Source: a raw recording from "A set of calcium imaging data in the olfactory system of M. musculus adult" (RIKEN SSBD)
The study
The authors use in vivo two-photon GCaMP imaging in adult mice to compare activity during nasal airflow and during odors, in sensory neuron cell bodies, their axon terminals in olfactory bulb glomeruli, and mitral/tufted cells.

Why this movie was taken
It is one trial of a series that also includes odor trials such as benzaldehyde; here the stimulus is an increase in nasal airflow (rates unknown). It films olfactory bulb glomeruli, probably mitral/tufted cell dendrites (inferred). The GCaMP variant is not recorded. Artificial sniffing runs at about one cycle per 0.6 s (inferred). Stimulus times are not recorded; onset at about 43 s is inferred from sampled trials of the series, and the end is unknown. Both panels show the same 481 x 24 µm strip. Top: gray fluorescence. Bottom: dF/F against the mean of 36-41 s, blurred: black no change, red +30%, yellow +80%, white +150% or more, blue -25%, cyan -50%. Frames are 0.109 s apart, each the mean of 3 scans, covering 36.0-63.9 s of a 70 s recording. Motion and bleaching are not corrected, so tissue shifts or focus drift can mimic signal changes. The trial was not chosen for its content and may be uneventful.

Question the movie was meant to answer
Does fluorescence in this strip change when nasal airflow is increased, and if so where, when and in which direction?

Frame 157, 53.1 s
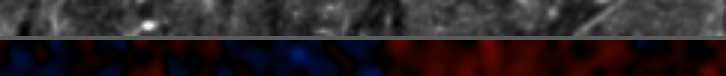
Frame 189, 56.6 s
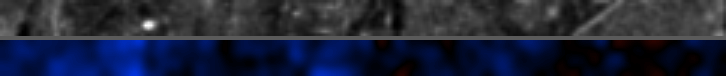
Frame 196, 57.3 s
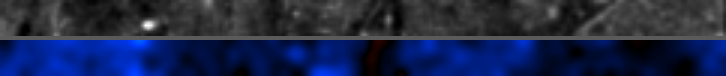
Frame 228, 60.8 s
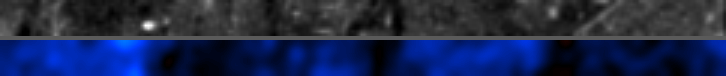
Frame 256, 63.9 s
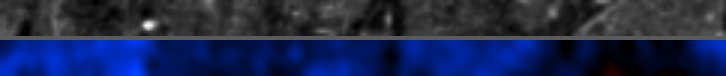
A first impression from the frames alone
After the presumed end of extra airflow, both glomeruli fall below rest and lose the sniff pulses they had before the stimulus. Seen: from about 55.9 s the left domain falls to about -17% and the right to about -12%. Their 0.6 s swings shrink to about 1% either side of the mean, from 3-5% before onset, and stay small almost to the end. The dip keeps the sharp domain borders and is deepest where the response was largest. The left fall (about 17 points from a mean near zero) exceeds the full pulse height just before it (about 10 points), so losing the pulses alone is not enough; a steady component also seems to be lost. Inference: the reference level may not be a quiet state but may include sniff-driven drive that is withdrawn after strong flow, through sensory adaptation, presynaptic inhibition or a real drop in nasal flow. Slow focus drift could add to the level but would not by itself abolish the pulses.

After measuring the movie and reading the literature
Smell glomeruli quieter than rest after strong airflow
In one recording, after about 12 seconds of stronger air through a mouse's nose, four of six measured regions of its smell relay became dimmer than before the stimulus and pulsed about half as much or less with each artificial sniff for at least 7 seconds; whether the nerve cells had adapted or the airflow itself had dropped cannot be told without an airflow record.

The cause cannot be settled from these files: nasal pressure, no-stimulus trials and a second airflow trial are all missing. What can be settled is the event. When more air was pushed through this mouse's nose, the left and right domains brightened by nearly 80% and sagged over a few seconds. From 55.9 s they fell, with a time constant near 0.65 s, to -16% and -12%, below the troughs between their resting pulses, so a steady part went as well as pulses. In 4 of 6 regions, and 16 of 21 bins, fall and pulse loss go together; pulses shrink to 29-51% but are not abolished. The gap and far-right regions fall only about 3% and keep most of their pulse, though their ratios are imprecise. Raw peak-to-trough sizes agree. Drift, focus, motion and frame averaging do not explain it, although a small left-side decline began before onset.

The odor trial of the same strip is a useful control. At the same clock time the left domain, which benzaldehyde did not excite, has no dip and full pulses, so recording time alone is not the cause. During the odor that domain sat below 'rest' with reduced pulses, released at about 55.7 s. 'Rest' therefore seems to include airflow-driven activity, as the reader proposed, in line with rat and mouse work in which less nasal flow lowers bulb activity.

Why that drive is withdrawn is open. For adaptation: all 11 strongly excited bins show the loss, the rhythm continues, and the region benzaldehyde excited most shows it too, with no known flow change. Against: 5 of 10 weakly excited bins show it as well, only 1 of 5 odor-excited regions repeats it, a larger odor peak gave a smaller dip, left pulses were still enlarged late in the flow step, and recovery in 7 s is slight. A base flow left lower than before fits several of these better, but not the unequal pulse loss (0.29 to 0.86) or the odor case. I put reduced flow near 45% and adaptation near 40%, which is lower than I first judged.

The nearest paper opened, PMC3027679, shows that flow sets baseline and rhythm in steady states; PMC4585128 shows habituation after odor. I found no account of a flow-step aftermath in the passages read, but the likely source paper was unavailable. Left as new is a single-trial undershoot after airflow, new only if base flow was restored. Decisive tests: nasal pressure, repeats with longer recovery, and axon-terminal imaging.

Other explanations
1) Flow after about 55.8 s weaker than before the stimulus (pump, valve, mucus), about 0.45. FOR: dip follows pulse loss best (-0.92); weak responders fall as well (5 of 10 bins); little recovery; only 1 of 5 odor-excited regions repeats it; in rats, nasal flow off removes the respiratory rhythm and lower flow lowers mitral/tufted firing (PMC3027679). AGAINST: unequal pulse loss (0.29 to 0.86), rhythm persists, and mid2 shows the paired loss after odor with no known flow change. Non-linear responses to flow could make the loss unequal, so not excluded.
2) Bulbar inhibition outlasting the response, about 0.08. FOR: domain-bounded, fast. AGAINST: lasts over 7 s. Not separable from adaptation here.
3) Focus drift, motion, bleaching, about 0.04. FOR: uncorrected; left level already about -0.03 in the 2 s before onset and its pulse 0.82 of the first half, so a small drift is possible. AGAINST: shift 0.07 px or less, stable sharpness, 0.65 s fall with sharp borders; left domain normal at the same clock time in the odor trial.
4) Indicator or blood-volume undershoot, about 0.03; unlikely to halve pulses (inference).
PROCESSING: averaging 3 scans (9.2 frames/s) attenuates a 1.66 Hz pulse equally before and after, so it cannot create the change. The dF/F reference is a fixed 36-41 s mean; a raised reference would shift the level but not the pulses. Undisplayed detector offset and blur alter absolute percentages. The gray panel shows the same fall (r=1.00), but is the same raw data. Excerpting hides what preceded 36 s and any recovery after 63.9 s.

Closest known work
Nearest opened: PMC3027679, rat, artificial nasal flow of deodorized air. Same: flow sets mitral/tufted baseline and rhythm; off or low flow reduces both. Differs: steady conditions compared; no aftermath of a flow step in the passages read. What is left as new: the fall below rest with partial pulse loss after a flow step, domain by domain, in one trial; if flow was simply lower, little is new.
PMC13116878 (opened): awake mouse; glomerulus-specific basal activity partly driven by airflow, nostril plug lowers basal ratio to 0.78. Differs: 40-80 min plug.
PMC4585128 (opened): mouse mitral/tufted GCaMP2; 30 s odor cuts later odor responses to 70% at 1 min, recovered by 6 min, peripheral adaptation. Differs: odor test responses, not resting level or sniff pulses after airflow.
PMC8059884 (opened): mitral/tufted suppression with glutamate input below baseline, possibly sensory adaptation; odor only.
PMC7378796 (opened): sniff-locking; no flow-step aftermath in passages read.
PMC3398873 (opened), PMC12506969 (opened): searched passages show nothing on this.
PMC6596515 (Wu 2017, airflow patterns in the bulb): could not be opened.

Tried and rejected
'Pulses abolished': rejected, 29-51% remain in the four regions.
'Only excited domains are affected' : rejected, 5 of 10 bins with response 0.3 or less also show it.
'The odor trial repeats the rule': mostly not, 1 of 5 excited regions.
Global optical pulsing as source of the residual rhythm: mid keeps only 0.006. Lateral motion as its source: gradient R2 0.06 or less.
Separating resting pulse size from response size as predictor of the dip: collinear (0.79), partial correlations -0.60 and -0.56, undecided.
Dip against early response across odor-trial bins: only -0.46, with a slow late rise far right.

